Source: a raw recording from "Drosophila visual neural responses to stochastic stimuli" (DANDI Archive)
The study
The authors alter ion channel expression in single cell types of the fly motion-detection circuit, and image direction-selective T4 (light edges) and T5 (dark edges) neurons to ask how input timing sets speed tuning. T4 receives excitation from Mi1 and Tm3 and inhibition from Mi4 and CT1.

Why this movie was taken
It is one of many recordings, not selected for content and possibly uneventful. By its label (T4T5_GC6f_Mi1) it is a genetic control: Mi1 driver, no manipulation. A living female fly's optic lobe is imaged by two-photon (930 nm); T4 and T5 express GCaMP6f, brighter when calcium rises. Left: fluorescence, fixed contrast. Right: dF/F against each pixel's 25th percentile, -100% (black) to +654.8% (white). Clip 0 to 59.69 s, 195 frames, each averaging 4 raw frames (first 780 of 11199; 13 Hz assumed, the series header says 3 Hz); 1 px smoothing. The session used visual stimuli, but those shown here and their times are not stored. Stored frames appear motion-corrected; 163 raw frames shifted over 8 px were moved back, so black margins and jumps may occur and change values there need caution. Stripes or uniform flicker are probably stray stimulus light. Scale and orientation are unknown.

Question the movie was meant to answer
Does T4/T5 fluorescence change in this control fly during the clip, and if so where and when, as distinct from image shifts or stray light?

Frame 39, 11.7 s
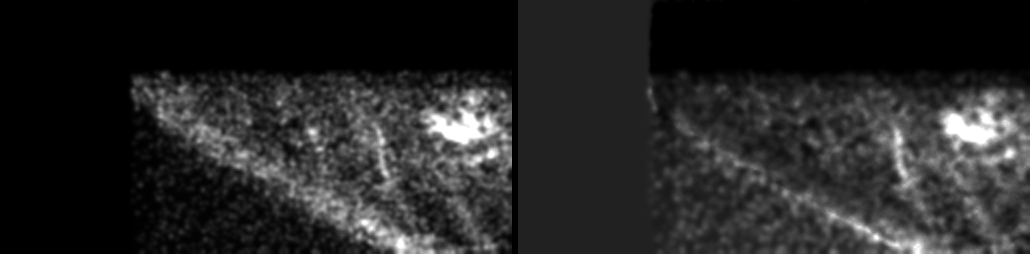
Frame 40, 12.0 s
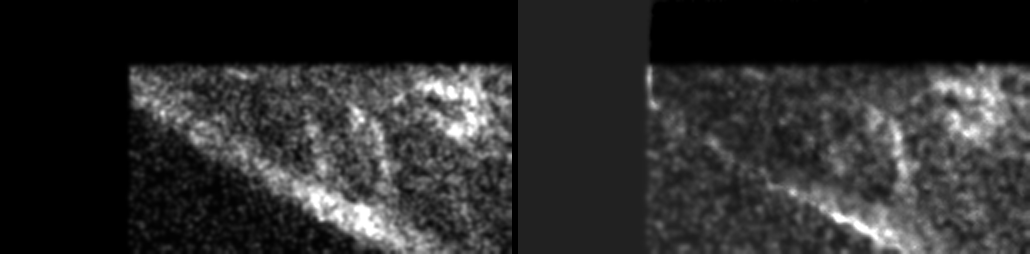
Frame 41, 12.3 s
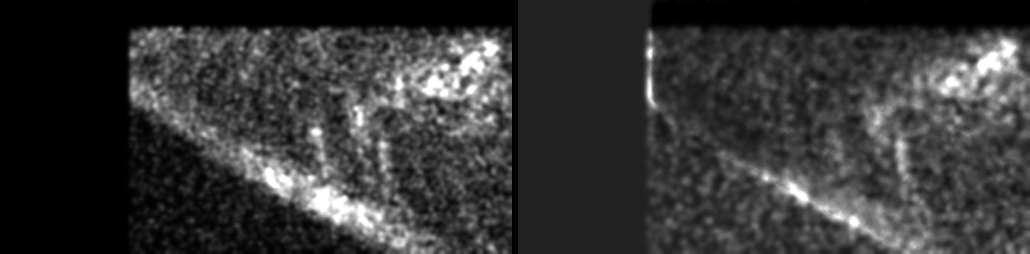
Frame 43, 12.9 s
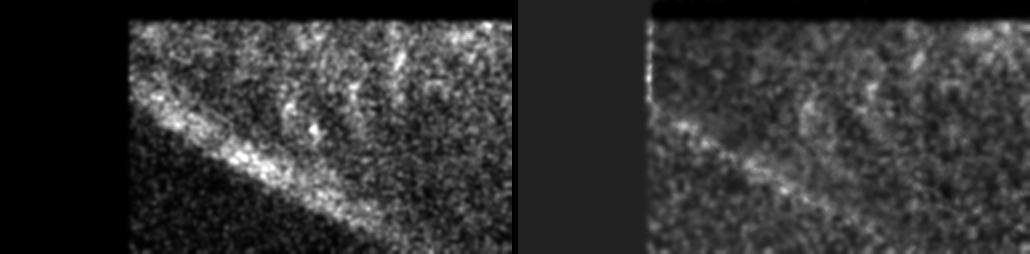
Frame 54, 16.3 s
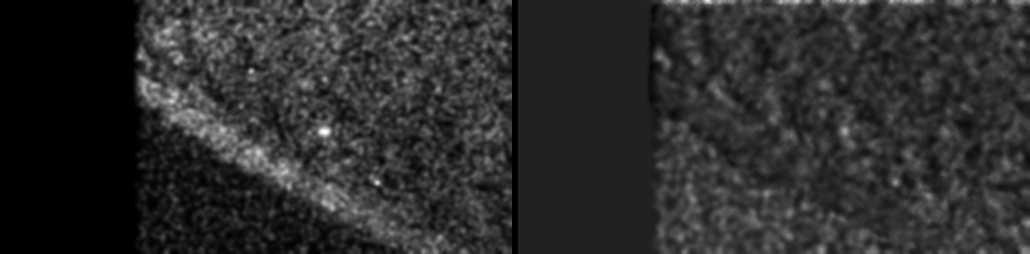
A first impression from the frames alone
The deep cluster looks stronger for one sweep direction, in both light and dark, while the strand and band do not share that bias. The cluster saturates broadly in the forward light sweeps (11.7 and 59.7 s) but is smaller and less intense at the mirrored moment of the reverse sweep (35.1 s). In the dark sweeps it is large at 24.0 s and only a spot with a tail at 47.1 s. The oblique strand at 47.1 s is not weaker than at 24.0 s, and the band is if anything brighter in the reverse light sweep. The return at 59.7 s argues against bleaching or steady adaptation. T4 and T5 axons are sorted by preferred direction in the lobula plate, whereas dendrites and fibre bundles mix subtypes, so a biased cluster and unbiased strand and band would fit terminals of one direction layer. That identification is an inference.

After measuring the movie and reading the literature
Deep fly-brain cluster probably one motion-direction layer
In one fly, a bright patch deep in the visual brain responded up to about twice as strongly when light or dark edges swept one way (both edge types, one full pair of sweeps each), probably because the view shows mainly one of the known direction-sorted output layers.

T4 and T5 neurons report moving light and dark edges; their axons end in the lobula plate, one layer per direction (PMC5582866). The first reader saw a deep cluster stronger in one sweep direction and guessed that it is one such layer.

The direct test of that guess in this fly failed: its light and dark direction maps do not agree (r 0.07). No z-stack or stimulus file exists to settle it.

The bias itself is real, in 2 of 2 complete sweep pairs of one fly. Stray light shows alternating light and dark edges, and activity runs in mirrored order in the second pair. Mean rise is 120 forward against 85 reverse for light and 118 against 51 for dark, quiet SD about 2.4; in the core it is about two-fold. Display clipping shrinks it, and in-plane shifts up to 8 half-pixels leave the ratio at 0.43-0.64. It is not uniform: the innermost columns show no light bias and the outermost edge has an inverted light peak. The band has no forward bias (73 against 108). The claim that strands are unbiased fails in the dark, where all three windows are weaker in reverse; in light they are mixed.

The support for the layer reading comes from other flies. In three of the five movies opened, forward and reverse edges light two adjacent bands, the reverse one 15-25 half-pixels to the right. Their light and dark maps agree (r 0.89, 0.93, 0.80), while their strand regions do not. One fly of the same genotype failed the test and one was not measured. Cropping the three positive flies like the main field gives a bias of 0.38-0.64, with inversion beyond the crop. Those windows were hand-drawn after viewing, and only positive flies were used. In the main movie, light-reverse signal rises at the right border, as a cut-off partner layer would; dark-reverse does not.

The main rival is tissue movement that depends on sweep direction. The band edge is displaced at forward peaks (32.7 at frame 41; quiet 23.9, SD 2.7), and a reference spot fades at frames 78-79. It may contribute, and z-shift was not tested.

So the cluster is probably (about 0.75) mainly one direction layer seen in a truncated field. The bias is seen; the layer identity and cause are inferred. Layered direction maps with GCaMP6f and ON/OFF edges are already published (PMC8769539), as are maps with gratings (PMC5047565). The source paper could not be opened. Nothing biologically new remains, so interest is low.

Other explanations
1. Focus or image shift that differs with sweep direction: about 0.15 as main cause; it may well add to the effect. For: the band's lower edge is at 32.7 full-res px at frame 41 and 29.6 and 29.0 at frames 78-79 (forward) v quiet 23.9, SD 2.7, while frames 111-115 (reverse light) are within 23.5-26.5; the bright spot's contrast falls to 70 and 44 at frames 78-79 (quiet mean 152, minimum 61); the band sits 3.4 half-px differently between light sweeps. Against: the spot keeps contrast 134-233 at frames 38-43 of the forward light sweep; in-plane shifts do not remove the bias, though they do not test z; the band is not weaker in reverse; 3 other flies show spatially separate bands.

2. General fading, adaptation or order: about 0.07. For: in the dark, all 3 strand windows also drop in reverse. Against: the forward light response returned at frame 195 with 482 saturated pixels, and light strands and band do not all fall.

3. Different stimulus path, speed or contrast in the two directions: about 0.03. The mirrored order argues for opposite sweeps, but the stimulus is not stored.

4. Margins hiding the cluster: under 0.03. The window was valid in every measured frame. The fixed right field edge is part of the main explanation.

5. Stray light: under 0.01; an offset of 17-19 units.

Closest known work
Nearest: PMC8769539 (opened). GCaMP6f in T4/T5 terminals in the lobula plate, ON and OFF edges in eight directions, tuning mapped by layer in 14 flies; adjacent oppositely tuned layers described. Same: indicator, cells, edges, layered direction code. Differs: known directions and layers identified. Nothing of biological substance is left as new here.

PMC5047565 (opened): two-photon maps in which each cardinal direction activates its own lobula plate sublayer. Differs: GCaMP5, moving bars or gratings.

PMC5582866 (opened): states the layer code (1 front-to-back, 2 back-to-front, 3 up, 4 down, citing Maisak et al. 2013) and T4 dendrites in the medulla, T5 in the lobula. Differs: single-column stimulation.

PMC5737883 (opened): single-subtype dendrites are direction-tuned, which would fit an unbiased band when all subtypes are labelled (inference).

Maisak et al. 2013 itself was not found in the collection.

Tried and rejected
First views and the margin check cropped the left panel at x=460 and lost the cluster; redone to x=512. Light/dark map correlation failed in the main fly (r 0.07) and in other2 (r 0.29, null 0.62), but found layers in 3 others. Spot tracking was too noisy to exclude focus change and partly points to it.

Could processing produce the bias? Display clipping shrinks it. Four-frame averaging with moved-back raw frames dims the margins, but the measured window was valid. Peak and integral used plain frame means, not projections; the side-by-side maps are means of the three brightest frames per pixel and could be distorted by tissue movement. The clip is the first 780 of 11199 raw frames, so a longer record could change the result. No other recording of this fly was available.

